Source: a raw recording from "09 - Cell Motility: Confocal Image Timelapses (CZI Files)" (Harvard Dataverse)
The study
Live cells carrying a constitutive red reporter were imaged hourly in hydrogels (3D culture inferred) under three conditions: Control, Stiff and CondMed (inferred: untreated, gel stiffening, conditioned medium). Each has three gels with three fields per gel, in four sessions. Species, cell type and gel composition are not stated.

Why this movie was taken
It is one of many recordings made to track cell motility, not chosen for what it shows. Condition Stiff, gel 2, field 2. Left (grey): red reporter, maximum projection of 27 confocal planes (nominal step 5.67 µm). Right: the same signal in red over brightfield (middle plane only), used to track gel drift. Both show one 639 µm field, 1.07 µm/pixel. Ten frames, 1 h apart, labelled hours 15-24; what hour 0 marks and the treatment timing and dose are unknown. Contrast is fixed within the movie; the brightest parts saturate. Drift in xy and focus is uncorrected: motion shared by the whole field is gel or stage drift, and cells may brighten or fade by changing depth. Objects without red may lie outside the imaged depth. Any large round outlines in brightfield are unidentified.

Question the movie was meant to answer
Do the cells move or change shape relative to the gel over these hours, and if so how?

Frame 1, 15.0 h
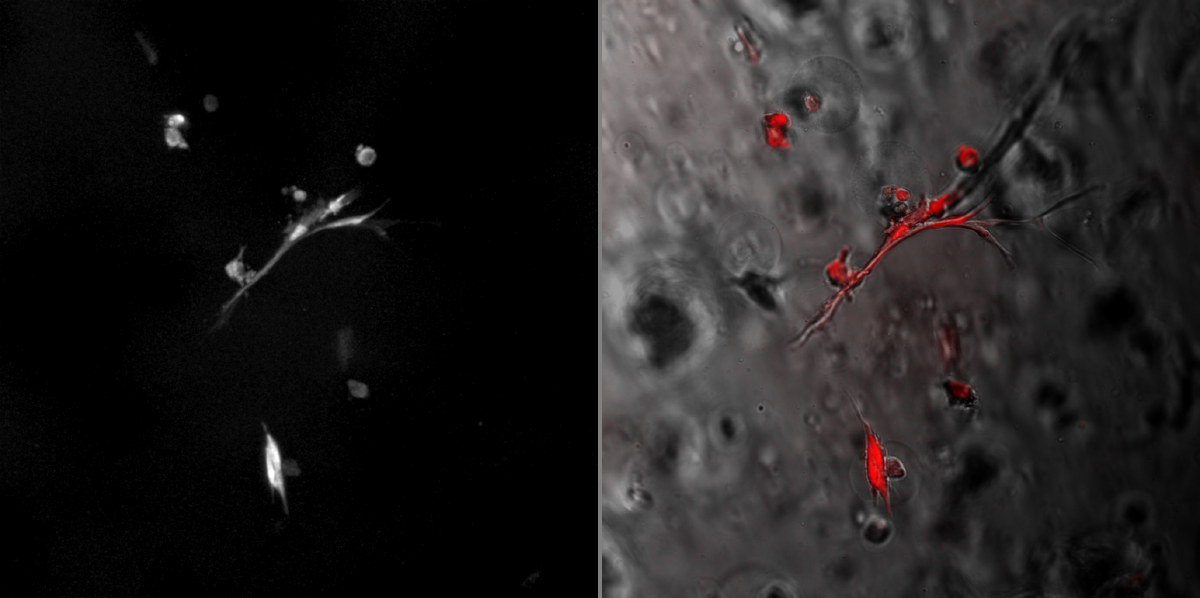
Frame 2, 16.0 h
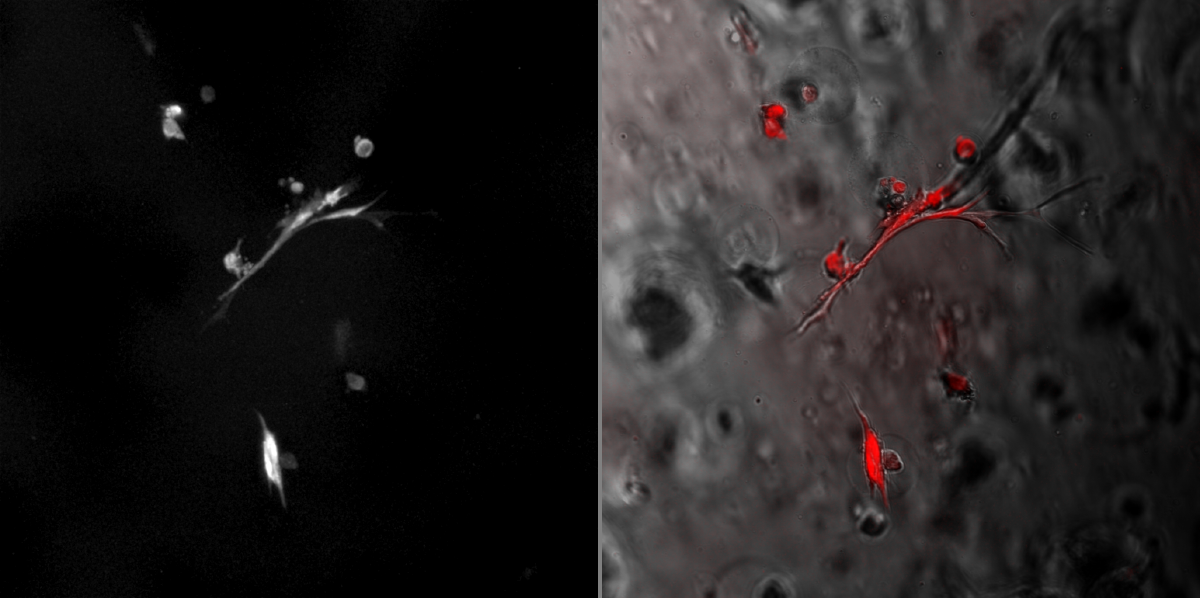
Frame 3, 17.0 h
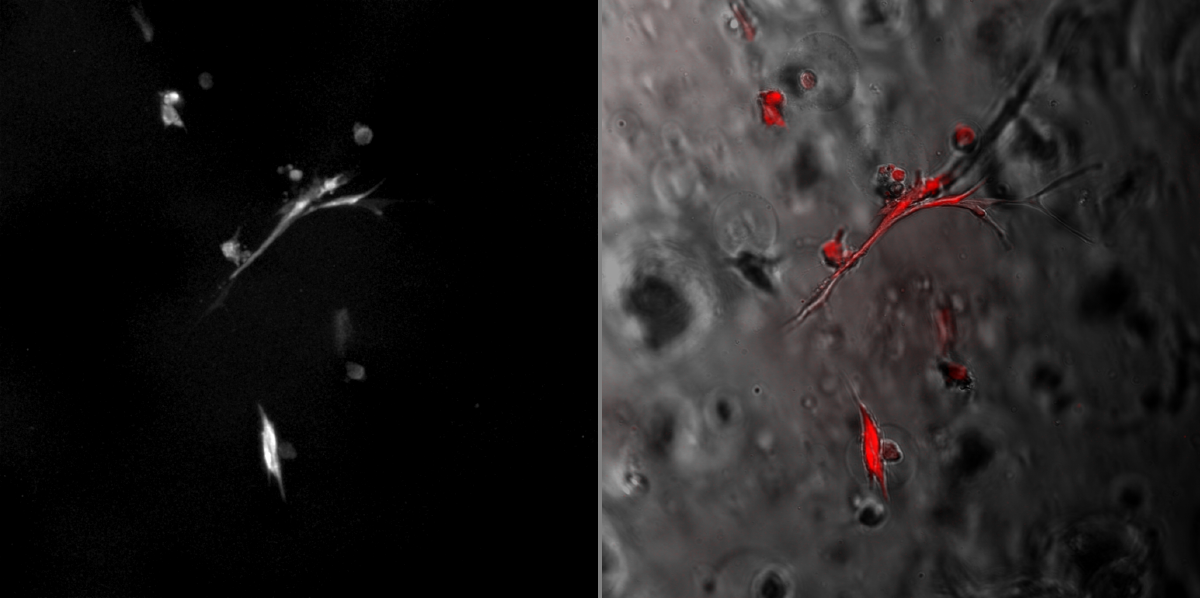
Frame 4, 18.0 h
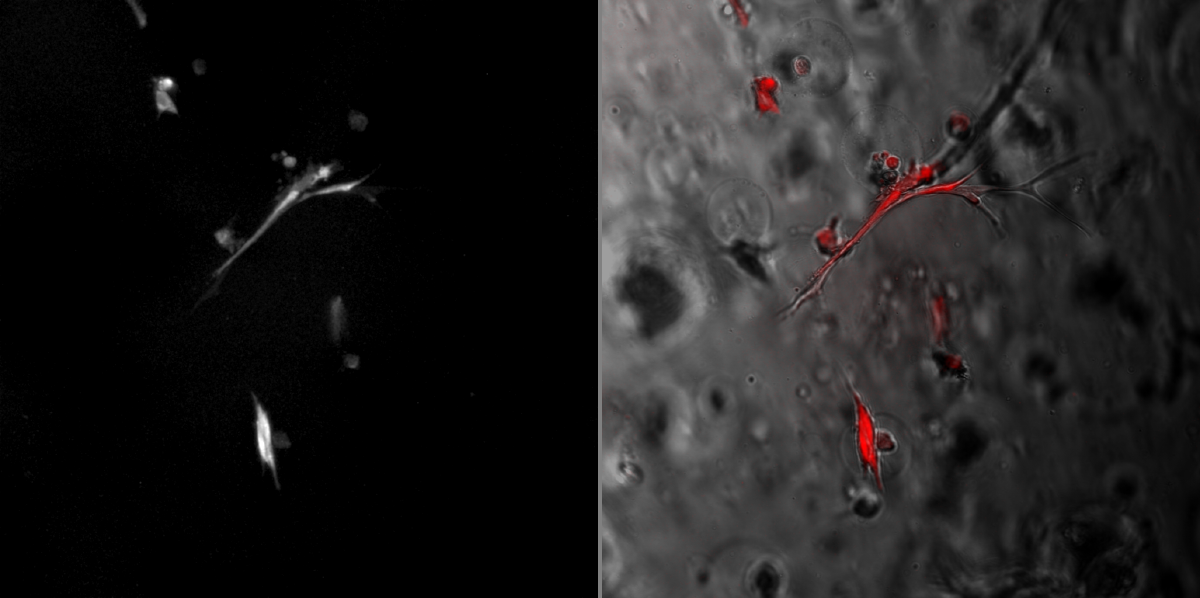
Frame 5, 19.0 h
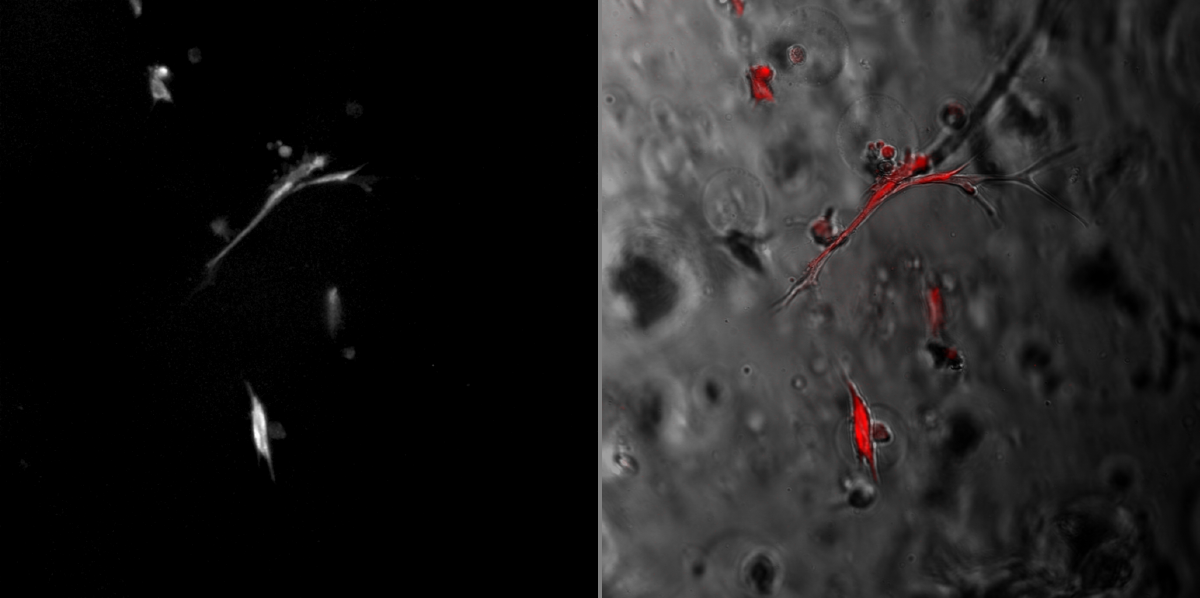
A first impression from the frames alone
The gel deforms anisotropically as it drifts, mostly before 20 h. Earlier measurement: this field lengthens about 3.7% on one axis and under 1% across it over 9 h, slowing after 20 h. A second field of the same gel behaves alike, a third Stiff gel stretches about 2% on both axes, and the two Control fields and one CondMed field checked change under 1%. The shared hourly drift also decays, from roughly 8-14 µm per hour up to 20 h to about 2-5 µm afterwards. Inference: the stiffened gel may still be swelling, relaxing or slipping in its holder, so its cells receive a slow mechanical stretch as well as a changed modulus. That would confound a comparison of motility with stiffness. So few cells are unlikely to strain a whole field this evenly.

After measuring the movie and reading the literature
Stiffened gels slowly stretch while being filmed
In 3 of 3 fields from two stiffened gels the gel itself grew by about 2 to 4% along one or both directions during filming and then nearly stopped, while neither of 2 control fields grew; why it grew, and whether the cells responded, was not tested.

What was not tested comes first. Nothing here shows why the gel grows: treatment time, chemistry and mounting are unrecorded, thickness was not measured, and the contrast is two Stiff gels against two Control gels. Whether cells respond was not established.

What is seen is that the cells in this movie sit in a gel that is itself growing. Between 15 and 24 h the field lengthens 3.7% along image y and 0.7% across it, with 87% of the lengthening before 20 h and none in the last hour. Drift falls from 8-14 to about 2-5 µm per hour. Expansion appears in 3 of 3 Stiff fields and 0 of 2 Control fields. The method recovers synthetic stretches to within 0.03%, and masking out the red cells changes little.

A second field of the same gel stretches 4.1% along y with the same time course (r=0.997) while drifting in y by the same amount the opposite way. Stage drift would carry both together. I infer that the fields lie either side of a stationary line, which the raw stage coordinates could check.

The practical test came out in favour. When one drift vector per frame is subtracted, red landmarks in the three Stiff fields keep 5.7-6.8 µm of median displacement over 9 h; subtracting the stretch measured from cell-free brightfield halves this to 3.2-3.6 µm, and helps 50 of 58 landmarks. In Controls it helps 19 of 42, as chance would. Landmarks can share a cell, so these are not cell counts.

Several results limit the claim. Strong anisotropy is confined to the one gel with two fields; gel 3 expands about 2% on both axes, unevenly between its halves. A sudden step in one Control suggests that refocusing can mimic about 0.2-0.3%, so I do not claim that Controls shrink. The CondMed field changes depth too much to measure.

I favour re-swelling towards equilibrium, with direction set by how each gel is held; bending, sliding, a disturbance at session start or chance between gels remain open. The principle is known: PMC9036035 warns that swelling stimulates cells separately from stiffness and shows elongation along the swelling axis, and PMC9364318 uses swelling strain to align cells. No source paper was found. What is new is the measured size and timing in these gels, and that motility here should be computed against a local affine reference.

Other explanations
1. Stage drift: cannot create strain or opposite y drift in two fields of one gel; may add the shared x drift. <2%.

2. Refocus, brightfield parallax, magnification: produces perhaps 0.2-0.3% (Control step), not 4%; red landmarks from confocal data follow the stretch. About 3%. Tilt would need about 16 degrees (inference). <2%.

3. Curling, unbending or sliding along a pinned edge: could explain anisotropy in gel 2 but not gel 3, and uneven strain within fields. Needs xz stacks. About 25%, alone or with swelling.

4. Session-start disturbance (transfer, medium change, warming): timing fits since rates fall through the session, but the two Controls did not expand. Possible with gel-dependent response. About 20%, overlapping swelling.

5. Cell-driven gel softening: would be expected to continue; gel 2 nearly stops by 23-24 h. About 5%.

6. Cell traction: expected to pull gel inward locally; the strain is the same with cells masked out. <3%.

7. Gel-to-gel chance unrelated to treatment: not excluded with 2 against 2 gels. About 20%.

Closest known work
NEAREST: PMC9036035 (passages opened). States that swelling should be minimised because it puts a mechanical stimulus on embedded cells distinct from stiffness, that swelling varies with stiffness in earlier systems, and shows cells elongating along the swelling axis set by rigid boundaries. Same: the confound and its directionality. Differs: swelling by weight, cells analysed after 3 days at equilibrium; the passages read give no hourly in-field strain during motility imaging.

PMC9364318 (passages opened): swelling-mediated strain aligns cells in PEG gels next to rigid blocks. Same: swelling as strain on encapsulated cells. Differs: imposed on purpose.

PMC6473751 (opening only; not opened): models diffusion and enzyme stiffening of a swollen gel; strain during imaging not seen in the opening.

Left as new: the size and time course of expansion in these particular gels, and that it accounts for part of the apparent cell displacement here.

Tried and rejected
- Stage drift, parallax and tilt as the source of the 2-4%.
- Could projection, averaging or excerpting make it? Brightfield is one plane, neither projected nor averaged over time. The red maximum projection could shift a tilted cell's position, but it agrees with brightfield. Downscaling is the same in every frame. Only hours 15-24 are seen, so the onset and any earlier strain are missing. No image plane through the thickness was available.
- CondMed as a negative control: too much change of depth.
- My earlier reading that Controls shrink: withdrawn; one of the two shows a step that looks like refocusing.
- One exponential for gel 2: rough only.
- A common stationary line for gel 3: not found.
- Gel 2 field 3, first interval: strain with almost no drift; repositioning possible, not shown.
- Threshold-based cell lengths: dominated by brightness changes, so no claim on cell response.

